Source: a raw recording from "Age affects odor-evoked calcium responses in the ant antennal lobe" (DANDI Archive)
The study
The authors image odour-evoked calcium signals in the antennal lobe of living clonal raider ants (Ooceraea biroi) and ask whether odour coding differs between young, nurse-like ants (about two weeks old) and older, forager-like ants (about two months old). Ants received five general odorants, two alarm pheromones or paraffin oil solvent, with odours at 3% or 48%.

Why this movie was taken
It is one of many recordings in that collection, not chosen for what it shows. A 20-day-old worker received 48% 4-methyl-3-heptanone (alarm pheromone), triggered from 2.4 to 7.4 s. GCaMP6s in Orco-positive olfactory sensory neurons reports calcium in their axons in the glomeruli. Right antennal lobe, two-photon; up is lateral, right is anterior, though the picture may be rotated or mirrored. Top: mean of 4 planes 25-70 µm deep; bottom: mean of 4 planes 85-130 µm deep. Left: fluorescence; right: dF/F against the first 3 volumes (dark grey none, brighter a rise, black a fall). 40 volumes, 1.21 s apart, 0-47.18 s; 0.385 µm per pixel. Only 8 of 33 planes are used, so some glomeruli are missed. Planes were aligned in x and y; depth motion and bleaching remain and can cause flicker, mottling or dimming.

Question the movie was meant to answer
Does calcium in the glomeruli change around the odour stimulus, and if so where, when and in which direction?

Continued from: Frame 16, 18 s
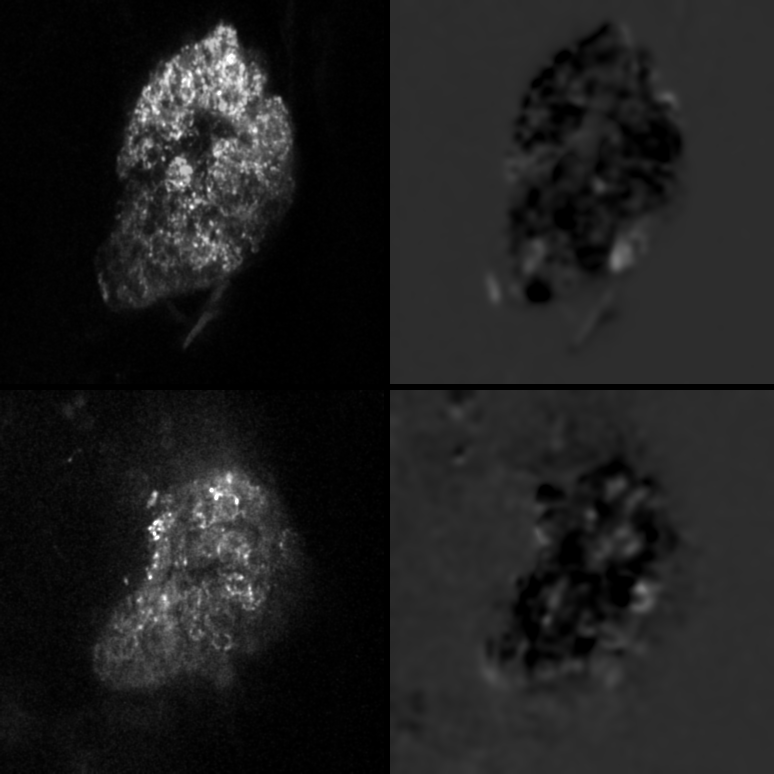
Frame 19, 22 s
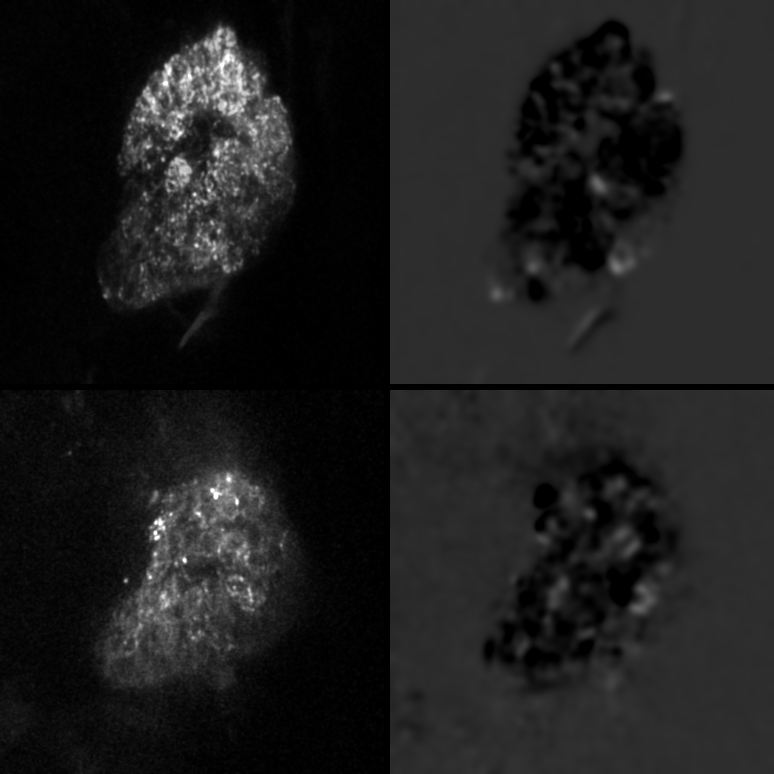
The brain appears to rock back and forth within the head, and the candidate terminals at the lobe's edge now fluctuate with it, about 14 s after the odour command ended. The tissue looks similar at 18 and 21 s, with the bundle's second branch visible and the deep decreases broad; at 19 and 22 s the branch and broad decreases fade. Haemolymph pumping or muscle contraction could cause this, although one volume every 1.21 s may miss its true rhythm.

The candidate terminals drop to about 20% above rest at 19 s, recover partly at 21 s and nearly reach rest at 22 s, as a hollow ring beside a widening decrease. The whole superficial lobe dims in the same volumes, so movement probably takes loaded terminals partly out of the planes; clearance may add to it. The thin strip at the basal tip does not follow: it stays about twice its resting brightness throughout, which favours a slow calcium rise there.

The compact decrease near the base shrinks, enlarges and shrinks again as its resting puncta return, vanish and return. Displacement therefore explains most of it. Dimming across the superficial lobe deepens by 22 s, probably from depth shift plus bleaching.

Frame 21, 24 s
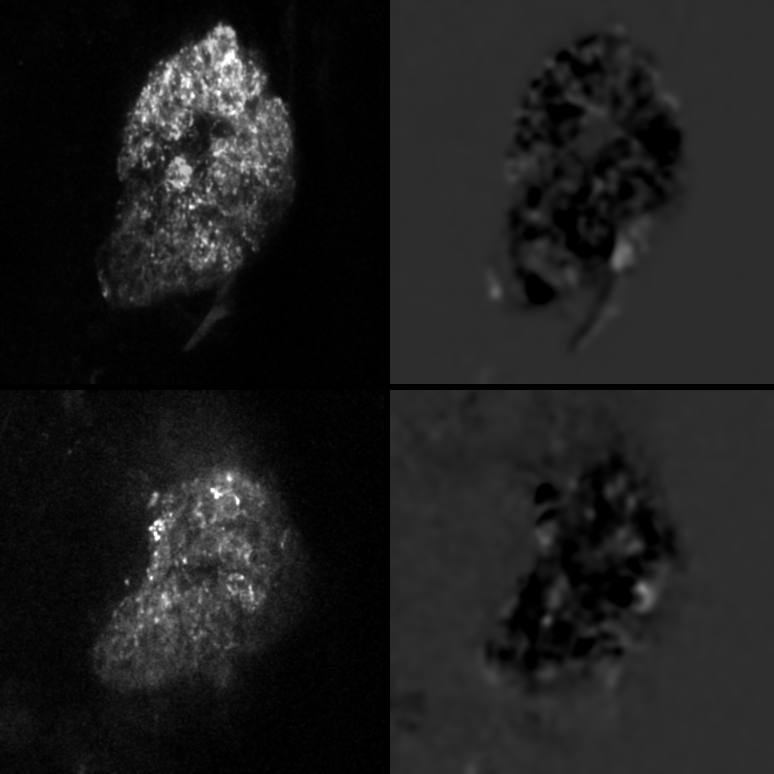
The superficial lobe rocks back toward its earlier position, almost 17 s after the odour command ended, and the terminals there give no sign of a new odour response. Dimming across this depth range, including the dark rim at its upper margin, lifts sharply by 23 s and stays lifted at 24 s, although mottling coarsens again. Bleaching would not reverse so quickly, so displacement probably caused most of the extra dimming at 22 s.

The candidate terminals refill from a hollow ring to an even patch at 23 s and reach about 60% above rest at 24 s. The near loss at 22 s was therefore probably not calcium clearance. Terminals that were still loaded would also return like this when the tissue moved back, so the rebound shows movement changing how much of the patch is sampled, not that movement created the rise. The strip at the basal tip is at its brightest so far at 23 s, about two and a half times rest.

The compact decrease enlarges at the same time, while the fibre bundle switches from mostly brighter to mostly darker than baseline, again linking these changes to motion. In the deep lobe, broad decreases return and the counterpart remains a hook beside a fall.

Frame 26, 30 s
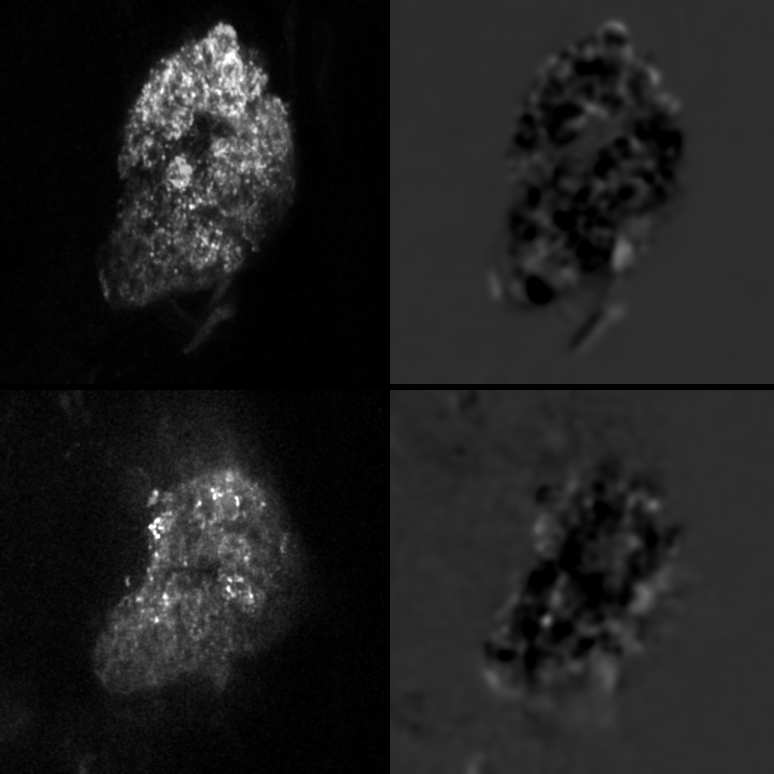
The brain keeps rocking within the head, up to almost 23 s after the odour command ended, and the sensory terminals show no new odour response. The largest jump comes at 28 s: a ring-shaped glomerular outline appears beside the core of the superficial lobe for one volume, with broad decreases around it, then both subside by 29 s. In honeybees, labelled sensory axons branch mainly in the outer regions of each glomerulus [PMC4148592], so a plane sliding through similar glomeruli here could create or erase rings without any calcium change. The fibre bundle's second branch and the deep granules' stacked falls also switch with this motion.

The candidate terminals at the lobe's edge hold about 50-60% above rest throughout and keep their size even through the jump at 28 s, so their signal does not simply mirror every movement. The strip at the basal tip starts to fade slowly, from over twice rest at 25 s to just under twice at 30 s. The compact decrease near the base changes little and has not recovered, which still fits lasting drift. In the deep lobe, the counterpart's hook softens as its neighbouring fall weakens and the basal crescent returns, again favouring displaced edges.

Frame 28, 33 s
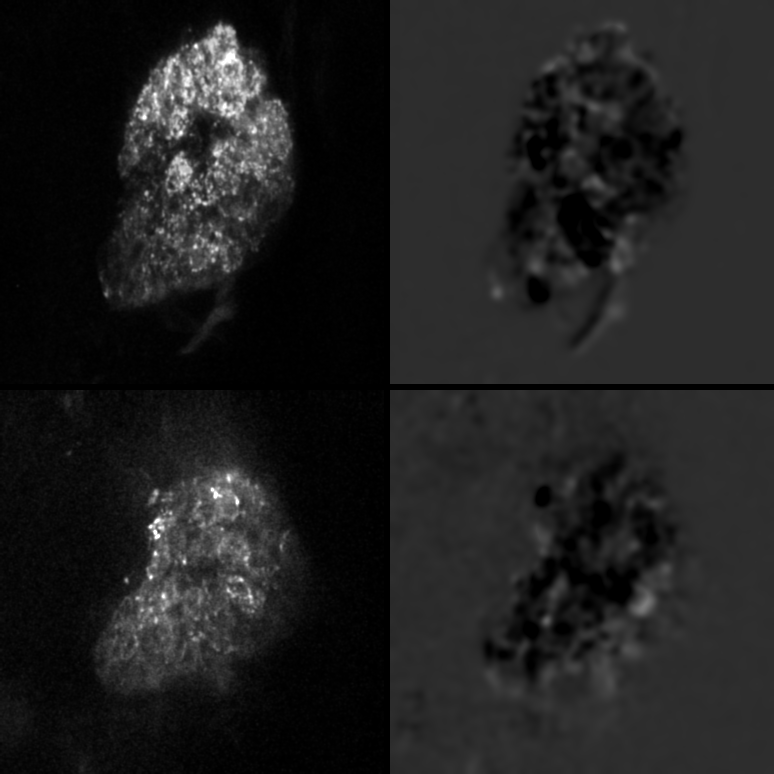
The antennal lobe makes another abrupt movement within the head, about 25 s after the odour command ended, and the sensory terminals show no new calcium response. The superficial lobe changes little until 31 s. By 33 s, a large elongated decrease has opened between the core and the candidate terminals, merging smaller falls. In the same volume, the compact bright glomerulus by the core loses its crisp round outline and many terminal puncta look drawn out, as if tissue moved while the averaged planes were being scanned. Inhibition could in principle lower calcium there, but such a sudden, late fall fits displacement better, and a similar one opened briefly at 21-22 s.

The candidate terminals hold an even rise of about 50% at 31 s, then break into a dimmer, patchy strip at 33 s as this decrease forms beside them, so movement again changes how much of the patch is sampled. The thin strip at the basal tip barely changes through the jump. The compact decrease near the base persists, slightly smaller. In the deep lobe, the counterpart gathers into a brighter spot just as a neighbouring ring-shaped glomerular outline sharpens, so a depth shift can explain that rise too.

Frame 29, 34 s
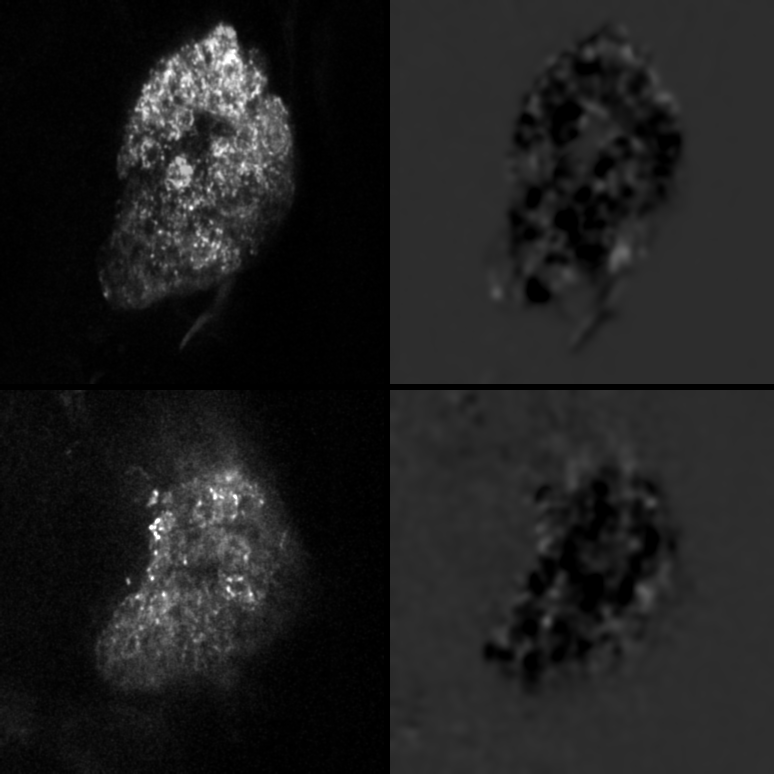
The superficial lobe settles after its abrupt movement, almost 27 s after the odour command ended, and the sensory terminals again show no new odour response. The large elongated decrease between the core and the candidate terminals breaks into separate small patches within one volume, while the compact glomerulus by the core regains its crisp round outline and the puncta sharpen. Recovering together, these changes support displacement during the scan, not inhibition, as the cause of the 33 s fall. The return is incomplete: mottled decreases still cover much of the lobe.

The candidate terminals gather back into a small patch as the neighbouring fall fragments, again following the tissue. The compact decrease near the base hardly changes through this movement, so a lasting deformation or sustained suppression there remains possible. In the deep lobe, the counterpart's bright spot weakens just as the nearby ring-shaped outline breaks into puncta, and the basal rises fade, strengthening the depth-shift explanation for both.

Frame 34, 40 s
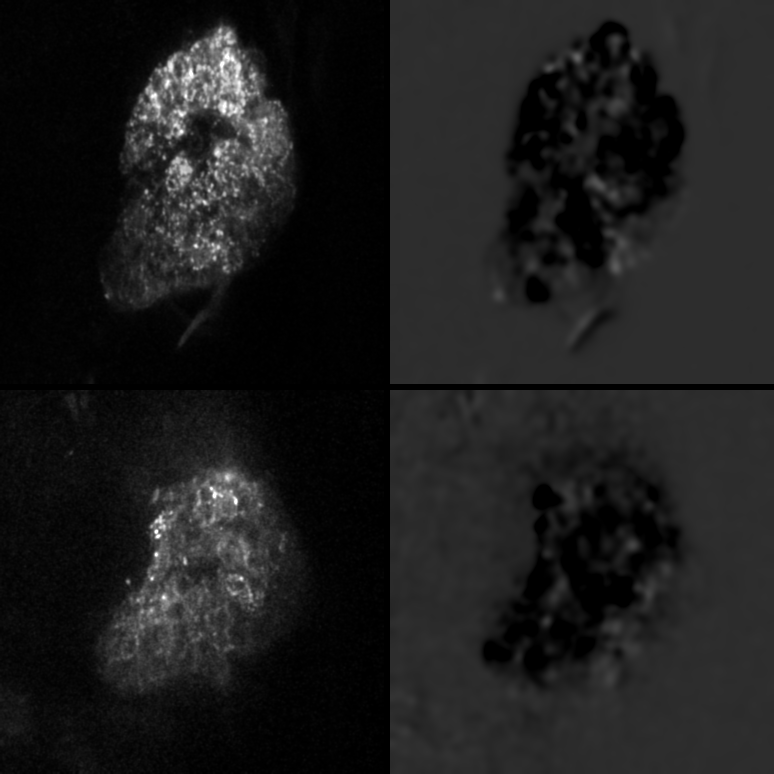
The antennal lobe moves abruptly again by 40 s, nearly 33 s after the odour command ended, and the sensory terminals show no new odour response. Through 39 s the superficial lobe only rocks modestly. Then, within one volume, comes the largest superficial change of the recording so far: decreases spread over the flanks and tip, the unlabelled core widens, and the compact glomerulus beside it loses its outline, as if the planes now cross more tract and fewer terminals. The elongated decrease between core and candidate terminals returns much as at 33 s, suggesting a recurring displaced position rather than inhibition.

The candidate terminals stay compact until 39 s, then break into faint specks as that decrease re-forms. The strip at the basal tip declines more gradually, from about 70% above rest at 35 s to under 40% at 40 s, as expected if calcium there is slowly returning toward rest. Some of this could still be drift.

The compact decrease near the base shrinks at 38 s, when the fibre bundle's second branch reappears, and enlarges by 39 s, so its stability at 34 s was weak support for suppression. In the deep lobe, the granules darken while a neighbouring ring-shaped glomerular outline sharpens, again fitting a depth shift.

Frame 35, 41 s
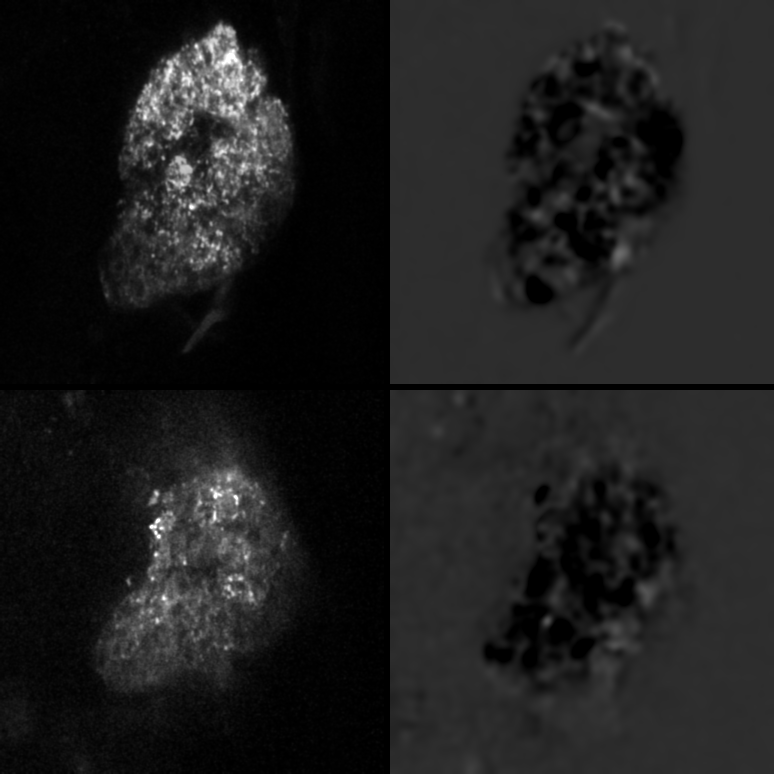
The antennal lobe springs partly back within one volume, almost 34 s after the odour command ended, and the sensory terminals again show no new odour response. In the superficial lobe, the compact glomerulus by the core regains its crisp outline, the core narrows, and the decreases at the tip and along one flank break up. This repeats the recovery at 34 s and supports a transient displacement rather than inhibition. A broad decrease remains on the flank opposite the compact glomerulus, so the return is incomplete or the tissue is still deformed there.

The candidate terminals regather from specks into a compact bright spot as the neighbouring elongated decrease fragments, too quickly and too closely tied to this movement to suggest renewed firing. The compact decrease near the base persists through the jump, so lasting drift or suppression there remains unresolved. In the deep lobe, the ring-shaped glomerular outline breaks into puncta as the granules' fall shrinks, again fitting a depth shift, although many basal decreases persist.

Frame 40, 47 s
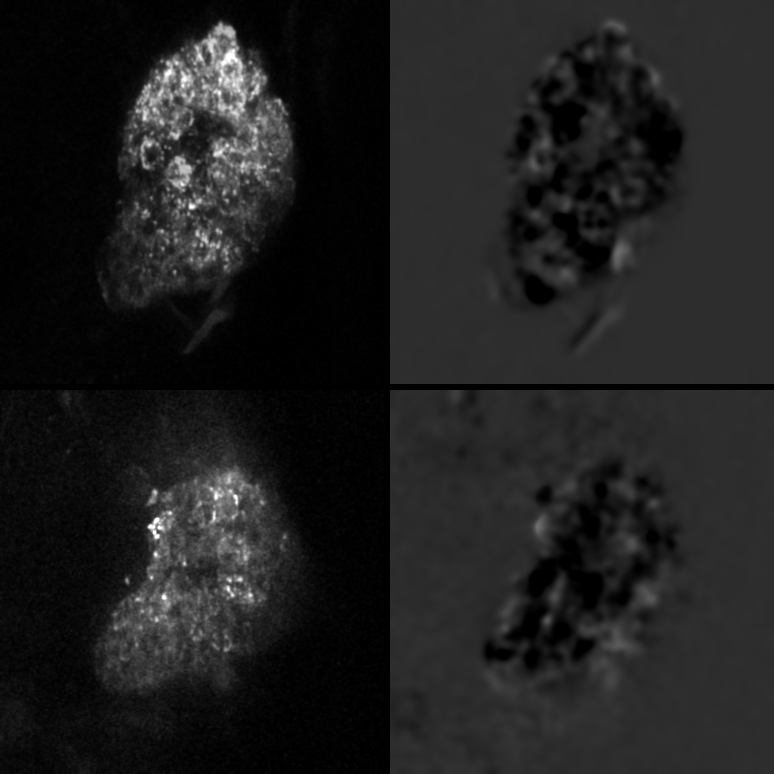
The antennal lobe settles into another shifted position by the end of the recording, almost 40 s after the odour command ended, and the sensory terminals show no new odour response. A ring-shaped glomerular outline is back near the compact glomerulus by the core from 44 s and remains through 47 s. It rises along its rim without filling, as expected if the planes moved into a glomerulus with terminals around its shell. The fibre bundle's second branch returns over the same volumes. In the deep lobe, the basal crescent brightens from 42 to 45 s then weakens, while the granules' fall partly turns to a rise, again fitting displacement.

The candidate terminals at the lobe's edge end about 50% above rest, without returning to baseline. Drift probably contributes, but they rose during the odour command and stayed raised when the tissue matched its resting pattern, so a long-lasting pheromone response is at least as likely. The strip at the basal tip has faded to about 30% above rest, close to full recovery. These two small rises are the best evidence for a response to 4-methyl-3-heptanone. The compact decrease near the base persists and is probably displacement. Responses in the 25 unused planes could be missed.

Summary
Odorants open receptor–Orco channels in antennal sensory neurons. Their spikes load axon terminals in the antennal lobe with calcium, which GCaMP6s reports as presynaptic input. At 0-2 s the terminals were at rest. During the odour command (2.4-7.4 s), terminals at the superficial lobe's edge near the fibre bundle began to brighten at 6 s and were over 40% above rest by 7 s. They peaked above 80% at 17 s and ended near 50%. A thin strip at the margin of the basal tip rose from 8 s, reached about two and a half times rest at 23 s and faded to about 30% above rest by 41 s. A compact decrease between them began by 5 s and persisted. From about 11 s, motion disturbed both depth ranges: ring-shaped outlines and the bundle's second branch came and went, and abrupt shifts at 28, 33 and 40 s partly reversed within about one volume. The general dimming, about 15%, probably combines depth drift with bleaching.

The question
Probably yes: calcium rises in two small places, with moderate confidence. The edge patch started during the odour and stayed raised at 12 and 18 s, when its surroundings matched rest. It also dipped with movement and did not recover, so drift contributes. A weaker rise occurred there when this ant received the same odour again, but not with 4-methyl-3-heptanol. The basal strip rose and largely recovered, and did not follow the rocking. It also brightened in this ant's repeat and with the alcohol, so it may be shared by both pheromones or reflect a repeatable movement; no solvent trial of this ant was available. Both rises exceeded any in a solvent trial of another ant. The decrease is probably displacement: it tracks the loss of its resting puncta, and the repeat lacked it at the matching site. With 25 planes unused, other responses could be missed.

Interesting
1. The rises outlast a 5 s command by tens of seconds. Another ant given this odour shows similarly long rises. Lingering pheromone, continued firing or calcium stores could sustain them; in Drosophila, 5 s odours recruit internal stores in sensory terminals [PMC3226658]. I am fairly sure they last, unsure why. Measuring odour at the antenna and blocking store release would test it.

2. Some glomeruli appear as rings (28 and 47 s), while the one beside the core looks filled. In honeybees, sensory axons branch mainly in the outer regions of glomeruli [PMC4148592]. I am moderately sure of the rings, less of the difference, because plane position matters. A fixed stack with synaptic and projection-neuron labels would test it.

3. The lobe rocks and sometimes jumps. Muscle contraction or haemolymph pumping could cause this, and alarm pheromone might increase it. I am confident of movement but not its cause. A calcium-insensitive red marker in the same axons, with solvent trials in the same ant, would separate movement from calcium.

